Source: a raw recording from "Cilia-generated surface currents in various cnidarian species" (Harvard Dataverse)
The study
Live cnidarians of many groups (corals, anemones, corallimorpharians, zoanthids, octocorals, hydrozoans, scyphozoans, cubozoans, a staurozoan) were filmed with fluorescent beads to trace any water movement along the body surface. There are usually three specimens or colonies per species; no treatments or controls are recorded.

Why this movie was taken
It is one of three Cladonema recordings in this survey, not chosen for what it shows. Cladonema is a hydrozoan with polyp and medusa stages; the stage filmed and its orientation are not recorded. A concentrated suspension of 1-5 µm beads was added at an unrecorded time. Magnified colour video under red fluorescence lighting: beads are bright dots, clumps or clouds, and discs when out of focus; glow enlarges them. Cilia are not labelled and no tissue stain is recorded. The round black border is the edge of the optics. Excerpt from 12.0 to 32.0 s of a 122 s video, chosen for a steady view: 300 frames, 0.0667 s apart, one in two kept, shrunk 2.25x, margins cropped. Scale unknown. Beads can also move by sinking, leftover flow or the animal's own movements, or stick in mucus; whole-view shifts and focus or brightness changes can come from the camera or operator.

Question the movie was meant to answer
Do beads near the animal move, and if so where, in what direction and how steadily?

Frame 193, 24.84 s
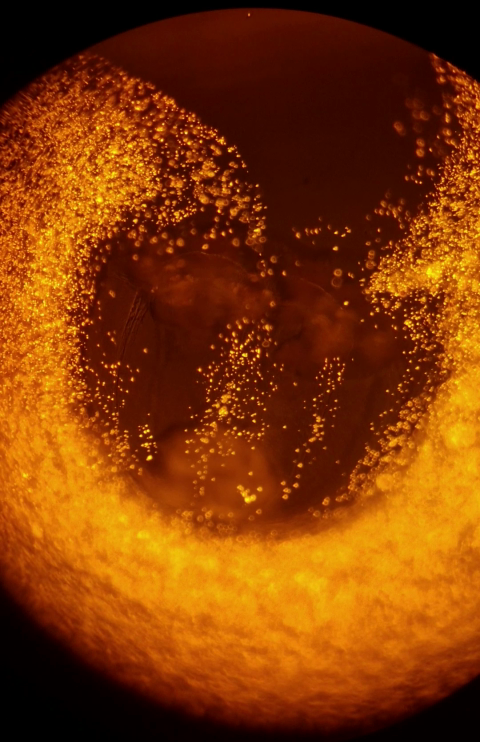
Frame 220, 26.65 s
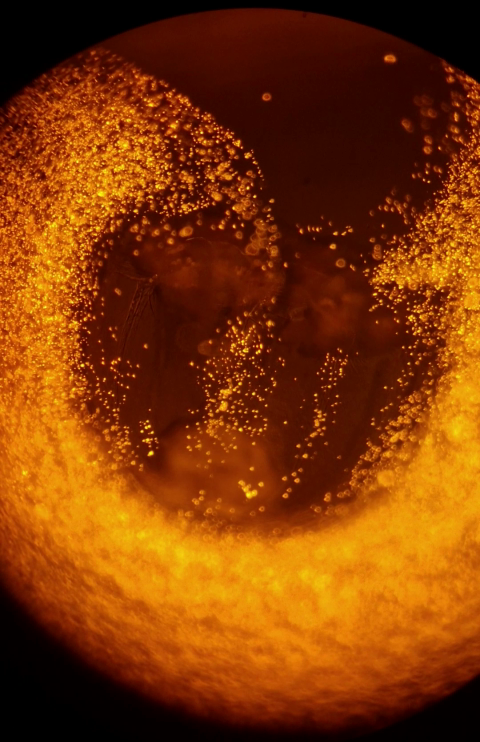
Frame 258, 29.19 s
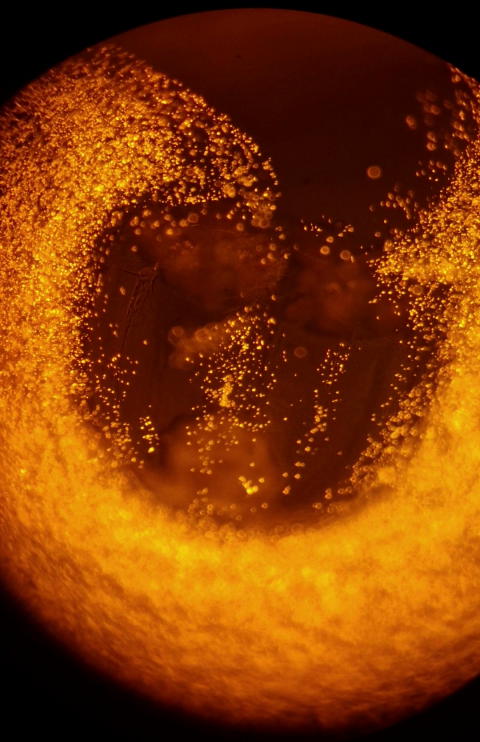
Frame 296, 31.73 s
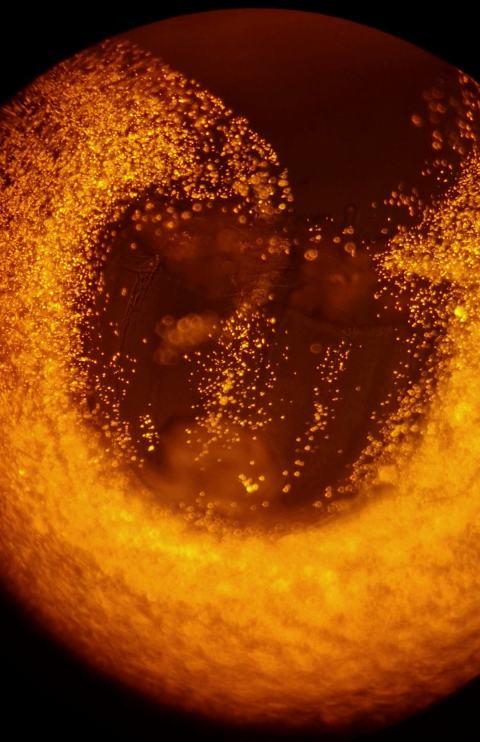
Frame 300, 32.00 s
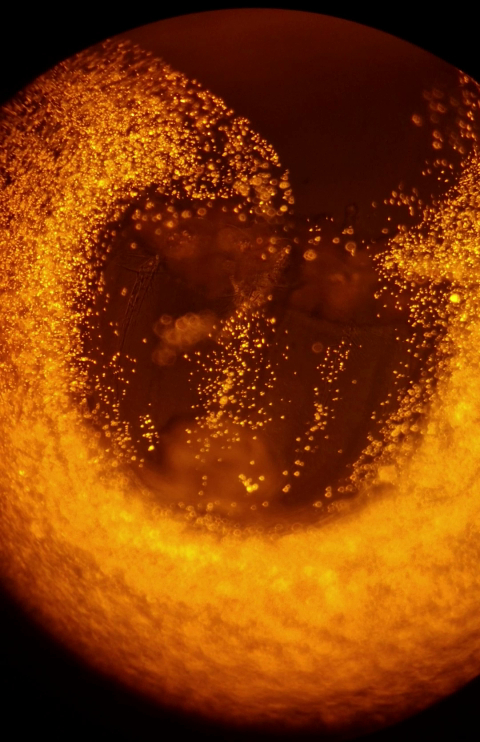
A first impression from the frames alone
Entering beads collect in a compact, one-sided cloud instead of mixing through the cavity. Seen: faint discs beside the central patch become a compact defocused cluster by about 27.4 to 28.5 s, which stays in nearly the same place to 32.00 s while enlarging and shifting slightly sideways. Only an isolated disc or so shows on the other side of the patch, and the cloud does not visibly reach the apical tissue. Inference: the stream may turn and stall as the head of a slow jet, or it may meet the unseen manubrium, whose mouth or mucus could intercept particles. The second reading would link slow refilling to feeding. Beads lying above or below the bell are not excluded.

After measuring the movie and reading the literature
Relaxing jellyfish bell draws in bead cloud
In one small resting jellyfish a compact cloud of beads gathered on one side of the bell as the bell slowly relaxed, and in a second one such a cloud grew, shrank and regrew with the bell's size, which fits ordinary bell refilling better than food capture.

What could not be settled comes first. The excerpt stops before the next pulse, so the fate of this cloud is unseen, and there is no focal scan to place it in depth. In the given movie only 1 of 2 relaxations produced a cloud.

What is seen: the animal looks like a medusa among settled beads (identification inferred). A defocused bead group builds up on one side of the central patch from about frames 206-218 and reaches 2095 px by frame 296, while the mirrored region stays roughly flat. It is not stationary: its front advances 48 px and slows. It forms as the bell relaxes after the last contraction at frame 137. Its growth is not proportional to margin speed: slow at first, fastest at 241-260, then fading. Both curves mostly rise, so this event alone cannot show cause.

Specimen 2 is the stronger test. In 3 of 3 main phases cloud and bell change together: both grow, shrink and grow again. Levels correlate at 0.966 and rates at 0.68, above all circular shifts tried, and the cloud is nearly constant while the bell is held contracted. This is one animal and three phases. Against it, the cloud lags at the start of re-expansion and still grows a little on the plateau, so inertia or a small ciliary inflow may add to it. Specimen 1 shows a brightening chamber but no measured widening, so it supports the cloud's recurrence only.

The feeding reading predicts retention. Earlier groups were largely cleared in 2 of 2 contractions that had one: specimen 2 from frame 55, and the given movie at frame 24, where the disc signal fell from 546 to 45 px in seven frames. Some discs in specimen 2 persisted and cannot be placed.

The best reading is refilling of a relaxing bell, about 75%; the one-sidedness and any link to feeding are untested. Projection could make a spread-out cloud look compact or place outside beads inside the bell. Excerpting removed the decisive pulse. Fixed thresholds did not create the specimen 2 result, which holds at four thresholds.

The source paper reports no surface currents in hydrozoans and, in what I read, nothing on bell filling. Refilling with a parcel later expelled is known in swimming Eutonina (PMC6784291). What remains is a slow, one-sided case in resting Cladonema.

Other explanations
Capture by manubrium or mucus, about 8%. For: compact, persistent; some defocused discs in specimen 2 lie in similar places at frames 1 and 112, across the contraction, though they may be stuck elsewhere. Against: 2 of 2 earlier groups were largely cleared, and this cloud keeps moving. Needed test, the next pulse, is outside the excerpt.
Ciliary inflow, alone or added to refilling, about 10%. For: plateau growth of 9.3 px/frame in specimen 2, and +411/frame at 291-300 here with the margin almost still. Against: 1.5 px/frame with the bell still and contracted in specimen 2; beads at the opening shift only a median 2-3 px in 10 frames with no steady direction when the bell is still (frames 33-52), but they shift about as little while it relaxes, so that test has little power. No cilia were imaged.
Slow jet inertia after filling could also explain plateau growth; not separable from a small ciliary part.
Beads above or below the bell, about 6%. For: defocused, depth unknown. Against: they enter along the opening path and move relative to wall beads.
Focus, camera or codec artefact, about 1%. No duplicate frames; nearby beads stay sharp. Small backward cloud jerks near 236, 262 and 290 coincide with apical dome jumps of unresolved cause.

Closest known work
Nearest: PMC6784291 (Eutonina indicans hydromedusa; passages opened). During relaxation stopping-vortex fluid passes the margin, refills the subumbrellar cavity, often keeps rotating there, and is expelled by the next contraction. Same: inflow in relaxation, a coherent parcel inside, expulsion. Differs: free swimming, DPIV, symmetrical in straight swimming, no several-second refill at rest. Left as new: only the slow, one-sided case in a resting Cladonema.
PMC3577916 (cubomedusae; passages opened): starting and stopping vortices, uneven in turns; other class, swimming.
PMC11985073 (Cladonema feeding; passages opened): tentacles bring prey under the umbrella and the manubrium ingests; no bead intake by refilling in the passages read.
PMC13111671 (source; passages opened): no surface currents in hydrozoans or medusae.
PMC9992524 (Cassiopea suction pumping; abstract only, not opened): bell-driven release of porewater, a scyphozoan.

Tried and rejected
Threshold areas in the given movie before frame 200 were not used as bead counts, because moving tissue fills the ROI; a ring-texture measure and direct viewing were used to look for a cloud in the 86-135 relaxation, and found none. The same measure rises for the visible cloud (5.05 at frame 200 to 10.3 at 300) and is raised at frames 5-22 (5.8-6.8), but tissue or patch beads may contribute. Central-patch tracking scored low and was dropped. An earlier specimen 1 figure, rim shift versus chamber brightness r=-0.94, is withdrawn as support: the tracker was erratic and a check shows the top and lower rims moving together, a shift rather than widening. Dome jumps every 22-28 frames in both specimens remain unexplained. Comb-like bead images at the opening were not interpreted.

